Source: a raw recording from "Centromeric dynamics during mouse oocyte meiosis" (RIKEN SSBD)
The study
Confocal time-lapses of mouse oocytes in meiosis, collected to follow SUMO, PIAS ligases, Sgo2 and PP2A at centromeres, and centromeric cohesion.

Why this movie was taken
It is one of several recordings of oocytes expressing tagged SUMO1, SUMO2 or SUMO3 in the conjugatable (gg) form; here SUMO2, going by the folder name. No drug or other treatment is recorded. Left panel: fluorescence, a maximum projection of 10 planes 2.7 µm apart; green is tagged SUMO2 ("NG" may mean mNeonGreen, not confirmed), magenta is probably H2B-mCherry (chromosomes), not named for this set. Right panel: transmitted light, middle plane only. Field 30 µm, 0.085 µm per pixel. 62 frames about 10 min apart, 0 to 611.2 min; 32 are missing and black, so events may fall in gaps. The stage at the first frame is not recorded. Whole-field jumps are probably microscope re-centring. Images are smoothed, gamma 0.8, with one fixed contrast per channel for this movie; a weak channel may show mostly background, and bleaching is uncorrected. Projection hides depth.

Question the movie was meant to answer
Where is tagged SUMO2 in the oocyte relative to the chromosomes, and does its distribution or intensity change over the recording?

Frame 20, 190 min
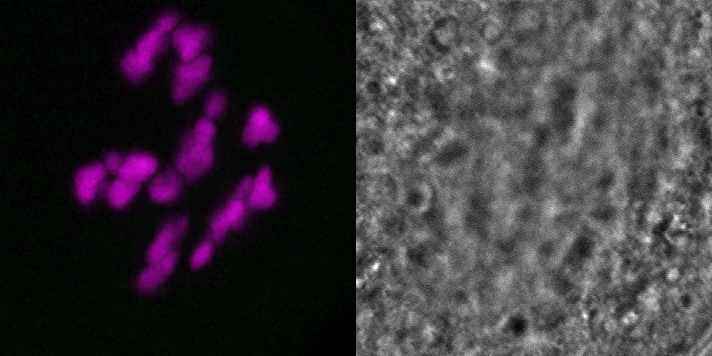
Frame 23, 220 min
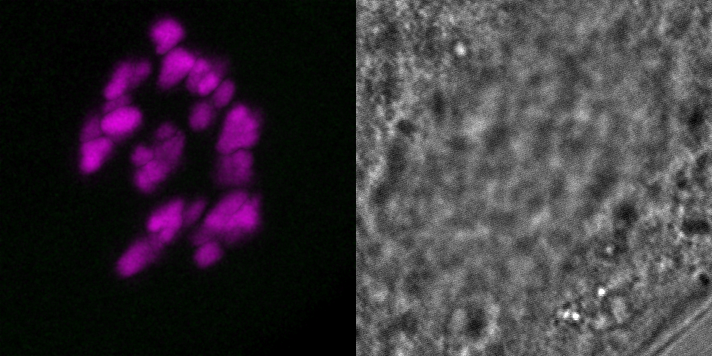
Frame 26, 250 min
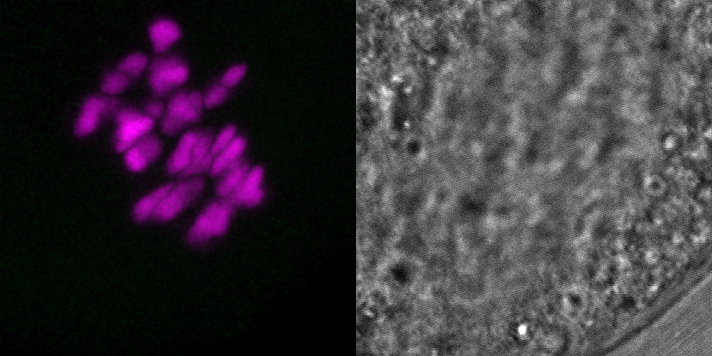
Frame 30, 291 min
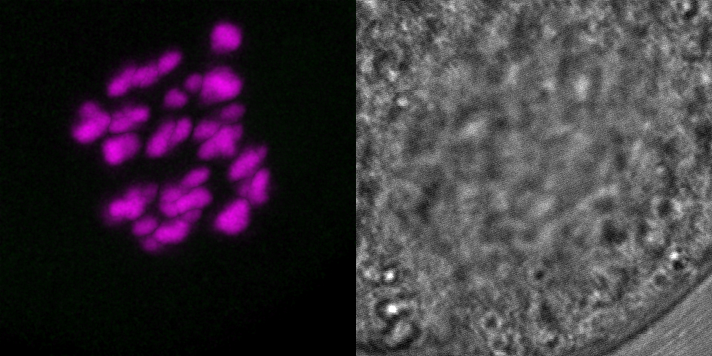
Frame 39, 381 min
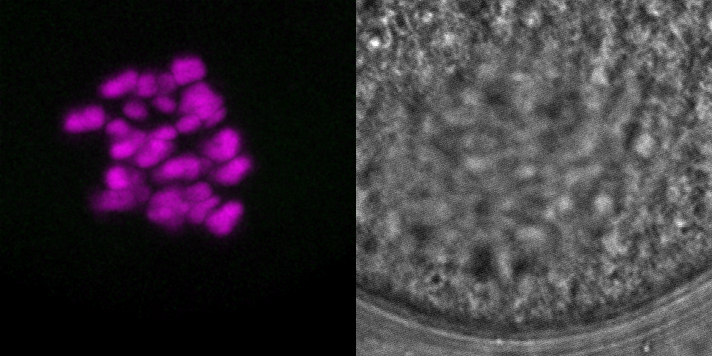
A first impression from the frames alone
The inferred spindle axis stays nearly parallel to the nearest cortex for over 200 min, up to the last view before anaphase. Seen: at 200 to 291 min the rods and the nearby cortex share the same oblique direction. At 381 and 411 min both have turned to run across the field. The shared turn suggests that the whole oocyte rotated, rather than the spindle rotating within it as the earlier notes allowed. Known: mouse oocytes usually bring one spindle pole to the cortex and divide with the spindle roughly perpendicular to it. Inference: this oocyte may have entered anaphase with a poorly migrated or parallel spindle, which could affect daughter size and furrow shape. The nearest cortex in view need not be the nearest in 3D.

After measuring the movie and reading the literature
Sideways spindle precedes anaphase in one mouse oocyte
In one mouse oocyte the chromosomes stayed lined up along, rather than pointing at, the nearest visible cell edge in all ten frames available over about 210 minutes, and then separated along that edge, but whether this changed the size of the daughter cells could not be shown.

Three tests this claim needs could not be run: a whole-cell 3D view, a spindle label and an actin-cap marker. A fourth, comparison with siblings, came out partly against the reader's consequence.

Mouse oocytes usually bring a meiosis I spindle to the cortex pole first. In this one oocyte the elongated bivalents instead lay within 17° of the nearest visible cortex in 9 of 9 measured frames between 200 and 411 min: 0-15° on hand-read membrane in 7 frames, 1-17° on a cruder automatic edge in 9. About 301 to 371 min has no images. Both angles turned about 40° together. The same rod measurement finds the usual perpendicular pose in sibling L8. The plate drew roughly 3 µm nearer, so the spindle was migrating, but side-on.

Rods report the spindle here: the anaphase sets at 431 min lie within 9° of the last cortex tangent and 17° of the last rods, at least 24 µm apart in plane. A projection could hide tilt, and one plane of transmitted light could miss a nearer cortex above or below. The small in-plane outline makes an off-equator plane plausible. Averaging rods hides outliers, as R of 0.63 at 381 min shows, but does not create a turning axis.

The reader inferred effects on furrow and daughter size. An indentation from the formerly parallel side does lie between the two sets at 431 min, but its left flank and the opposite cortex are outside the field, so a one-sided furrow is suggested, not shown. Arc fits gave polar-body diameters of 30-38 µm and disagree with one another. Against a special effect of orientation, perpendicular L8 also has an indentation on the visible side, and its contact, like those of L16 and SUMO3 L22, is about 27-30 µm or longer. So the cause of any large polar body is untested. Whether the whole oocyte rotated is undecided.

No sibling of five clearly repeats the pose to anaphase. L16 was near-parallel and then turned about 70° off its cortex, SUMO1 L2 was oblique, L8 was perpendicular, and two could not be tested. Nothing ties the pose to SUMO2.

The record is silent and the source paper was not found. The nearest opened paper, Wei and colleagues (PMC6168559), already describes untreated meiosis I oocytes with non-perpendicular spindles and their early near-side furrows and near-symmetrical cleavage. This movie fits as one more example. What remains is the hours-long tangential pose, which one projected oocyte cannot establish as a rule.

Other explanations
1) A nearer cortex above or below the plane faced a pole (25%). For: the 57 µm in-plane circle is smaller than the usual 70-75 µm oocyte (established knowledge), so the plane may be off-equator. Against: anaphase separation is at least 24 µm in plane, and an axis tangential to the outline is also tangential to a sphere. Not tested directly.
2) Rods do not report the spindle axis, or projection hides a tilt (5%). Against: anaphase axis within 17° of f42 rods.
3) Chance agreement through re-centring (under 5%). Against: both angles turned about 40° while staying within 17°.
4) For daughter size: large contacts are common in this preparation whatever the pose (50%). For: L8, L16 and L22. No uninjected control. Oil-like droplets lie near the spindle in four siblings (L9, L8, SUMO1 L2, L22), none seen in this field.

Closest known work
PMC6168559 (Wei et al. 2018, passages opened) is nearest. Same: untreated mouse meiosis I oocytes with non-perpendicular spindles (over 10° off) near the cortex; these furrow about 10 min earlier (n=11), on the near side only, and cleave near-symmetrically if no pole protrudes. They also report enlarged polar bodies in 9 of 64 mock-depleted oocytes. Differs: here one oocyte, chromosomes only, with a long pre-anaphase record. What is left as new: only the duration of the pose before anaphase, in one projected oocyte.
PMC7341875 (passages opened): furrowing within the oocyte and large polar bodies after Nampt depletion, through long spindles, not orientation.
PMC8448345 (passages opened): parallel spindle then rotation, in meiosis II.
PMC11095938 (abstract only): FMNL2 loss, failed migration, large polar bodies.

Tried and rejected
Automatic texture trace of cortex found no edge. Template flow for whole-oocyte rotation was inconclusive. Plate long-axis PCA was unusable, elongation 1.08-1.15 at f30, f31 and f42. My first claim that the f44 furrow is one-sided and the polar body specifically large was narrowed after a check. Source-paper searches failed.

